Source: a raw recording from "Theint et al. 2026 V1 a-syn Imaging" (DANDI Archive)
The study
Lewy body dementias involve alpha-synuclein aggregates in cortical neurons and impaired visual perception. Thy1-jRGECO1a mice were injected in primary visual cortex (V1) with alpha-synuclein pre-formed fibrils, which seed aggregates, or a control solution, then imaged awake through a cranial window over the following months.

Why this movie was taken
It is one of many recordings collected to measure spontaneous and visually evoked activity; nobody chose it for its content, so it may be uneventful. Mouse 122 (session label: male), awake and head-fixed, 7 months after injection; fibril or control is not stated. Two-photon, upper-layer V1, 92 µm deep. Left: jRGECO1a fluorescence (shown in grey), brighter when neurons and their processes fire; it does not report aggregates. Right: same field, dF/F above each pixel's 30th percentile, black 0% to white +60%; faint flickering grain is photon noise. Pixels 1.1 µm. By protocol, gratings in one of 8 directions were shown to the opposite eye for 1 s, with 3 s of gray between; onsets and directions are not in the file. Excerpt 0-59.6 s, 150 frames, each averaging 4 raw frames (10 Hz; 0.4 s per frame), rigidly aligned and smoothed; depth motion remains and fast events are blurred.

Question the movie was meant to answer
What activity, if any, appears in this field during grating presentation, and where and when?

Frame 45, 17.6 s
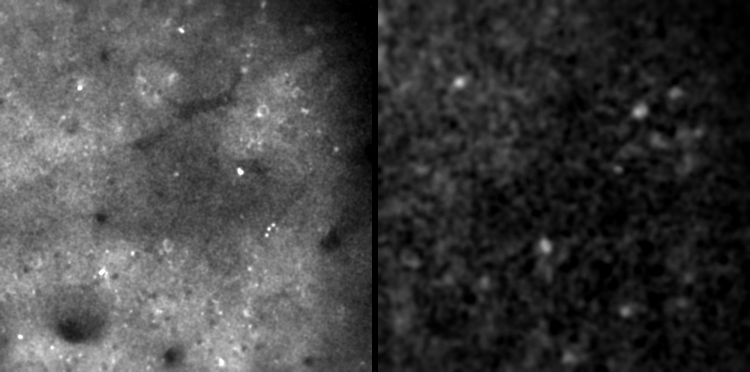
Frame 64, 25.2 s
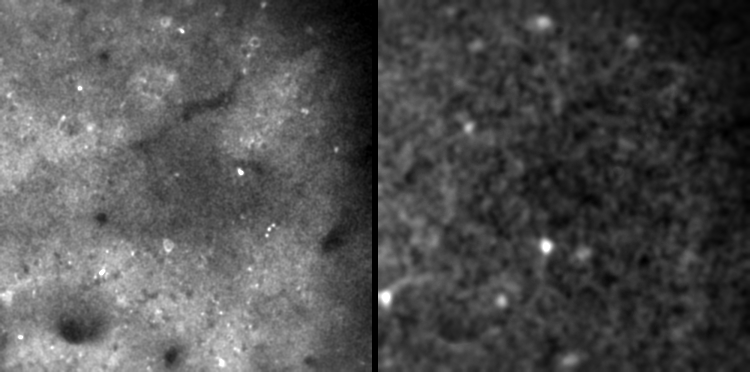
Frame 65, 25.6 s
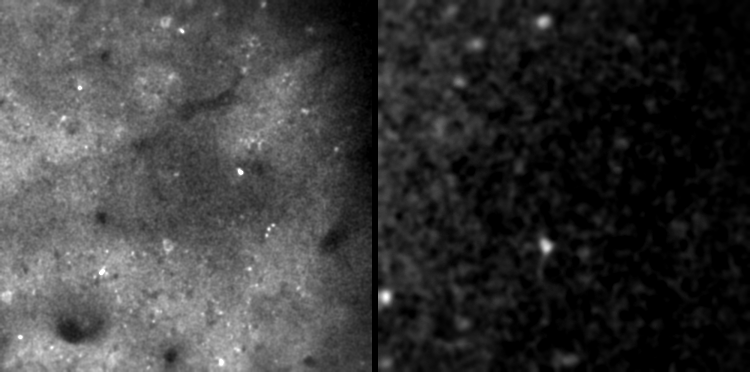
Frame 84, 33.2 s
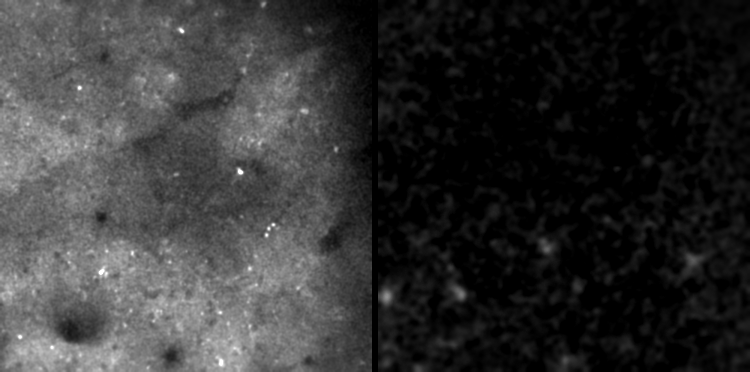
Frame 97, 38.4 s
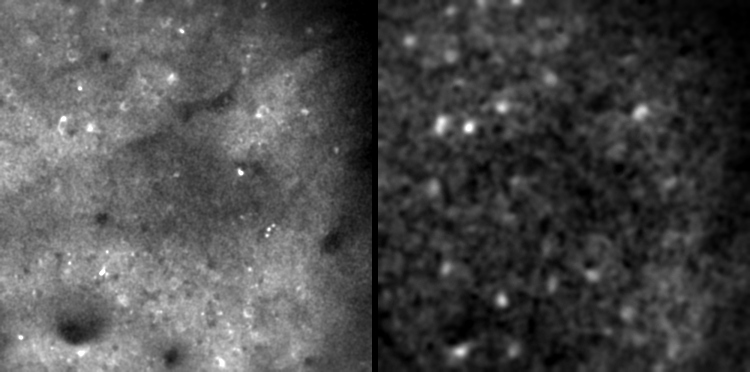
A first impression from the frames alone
Sets of partner cells recur 32 s apart, the time eight gratings take. Seen: at 17.6 and 49.6 s the same four partners of the rhythmic soma appear together at matching positions. One cycle earlier in each case, at 13.6 and 45.6 s, a different pair of left-hand somata is shared. 32 s is eight 4 s trials, and the protocol has eight directions. Inference: directions may have been shown in a repeating order, with the partner cells direction-tuned, so the sequence of ensembles would encode the stimulus even though onsets are not in the file. Against it: the 25.2 and 57.2 s partners differ, the 1.2 and 33.2 s responses are very unequal, and several of these cells also fire at other times. Chance or partial block randomisation remains possible.

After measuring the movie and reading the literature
Visual cortex activity repeats every eight gratings
In three of four grating recordings, from two of three mice, the pattern of active visual-cortex cells resembles itself 32 s (eight gratings) later, weakly in the movie first examined; a fixed repeating order of directions would explain this, but no stimulus log was available to check it.

Neurons in visual cortex prefer particular directions of motion. If eight gratings come in the same order over and over, the same cells should fire together every eight gratings, here every 32 s. The decisive check, a stimulus log, does not exist in the file, and the source paper could not be opened.

The named cells are real but weak evidence. One soma responds in 15 of 15 cycles, and its four partners are jointly active at 17.6 and 49.6 s, the second most similar of 105 cycle pairs. But the four also coincide at 29.2 s, the left-hand pair appears in 4 of 15 cycles, and 34 cycle pairs are more alike than 13.6/45.6 s. Two of the named cells respond in 10 or 11 of 15 cycles, so they do not mark one direction.

I then compared whole populations after removing the average grating response, slow drift and shared fluctuation. In this movie a lag of eight gratings is highest (z 2.2, p 0.011), but not securely after allowing for all lags (p 0.09), and only 4 of 7 matched pairs are positive. Alone it is suggestive.

The other recordings carry the case. The lag stands out at another depth of the same mouse (z 3.1, 5 of 7 pairs positive) and in a second mouse (z 3.8, 7 of 7). It is absent in a third mouse with 11 stimulus-locked cells (1 of 7) and in both black-screen recordings (1 of 7 each). So the count is 3 of 4 grating movies and 2 of 3 mice. Comparing lag eight with lags seven and nine gives p 0.018, 0.0002, 0.0009 and 0.60 with gratings, 0.81 and 0.15 without; I chose that contrast after seeing the first lags.

I simulated stimulus orders on real spontaneous traces. Block-shuffled or random orders reached z 3 in under 1% of runs; a fixed order did so in up to 20%. With 11 cells a fixed order was usually missed, so the third mouse decides nothing.

Measurements against: quadratic detrending made the spontaneous movies mildly positive (p 0.02-0.03), global brightness partly recurs in the main movie (0.29), and simulated random orders average slightly above zero. Averaging four frames makes a cycle exactly ten frames, which favours no particular multiple of 4 s. The 60 s excerpt holds fewer than two full sets of eight, so a second repeat cannot be tested.

Seen: recurrence at eight gratings. Untested: that direction is what repeats, and that the order is fixed or shared between recordings. Repeated grating sequences in V1 are standard (PMC8397766) and these mice have direction-tuned cells (PMC6181368). What is left is practical: the repeat can be detected without a log. It says nothing about synuclein.

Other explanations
1. Chance among near-regular responders: fits the 13.6/45.6 s pair and part of the four-cell match; about 40% for the named cells. Under 5% for the lag-8 peak in the two strong movies.
2. Order reshuffled within blocks of eight, or fully random: simulated z of 3 or more in under 1% of runs, against 3.1 and 3.8 observed; about 10%, including partly constrained shuffles that I did not simulate.
3. Slow state, arousal or detrending: quadratic detrending makes the spontaneous movies p 0.02-0.03 at lag 8 within a broad rise over neighbouring lags; the neighbour contrast is null there (p 0.81, 0.15); about 8%. A lag-3 peak in some grating movies, weaker in spontaneous ones, is unexplained.
4. Motion, brightness or processing: brightness partly recurs in the main movie (0.29) but not in the strong ones. Four-frame averaging makes a cycle exactly 10 frames, which favours no multiple of 4 s over another, and the baseline is one constant per pixel; about 2%. Pixel splicing was checked only in the main movie.
5. Intrinsic 32 s rhythm or replay: not seen in two spontaneous movies (4 months, one in the same mouse), which cannot exclude it at 7 months; about 2%.

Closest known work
Nearest: PMC8397766 (opened): two-photon imaging of awake mouse V1 with 8 repeats of a 12-direction grating sequence presented in order; grating responses are stable across sessions. Same: repeating grating order, recurring V1 responses. Differs: GCaMP6s, 2 s gratings with 4 s gray, ascending order, known log. Left as new: only that an eight-trial repeat can be detected blind, without a log, in these recordings.
PMC6181368 (opened): Thy1-jRGECO1a V1 cells are tuned to eight drifting directions. Differs: anaesthetised, stimulus known.
PMC8376248 (opened): evoked V1 ensembles recur over weeks, with a single-direction grating at random 1-5 s intervals; no sequence.
PMC8643497 (opened in passages): cortical circuit dysfunction after synuclein seeding; the passages returned contained no grating analysis.
PMC10849505 (not opened; abstract opening only): sequence learning in mouse V1; a different phenomenon.

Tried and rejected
Frame-lag correlation (main all sites p 0.04, locked p 0.006). Fixed response windows (main p 0.18-0.34, vary strongly with window), replaced by a whole-cycle measure free of window choice. Common direction order across movies: not established. Ascending order, which should raise lags 7 and 9 and perhaps 4: not seen. First power check copied the repeat into every cell and always detected it; too optimistic, replaced by sparse tuned cells. First segmentation missed the rhythmic soma because its own activity inflated its noise; redone in a check. Effect of fibrils: cannot be tested, treatment unknown.

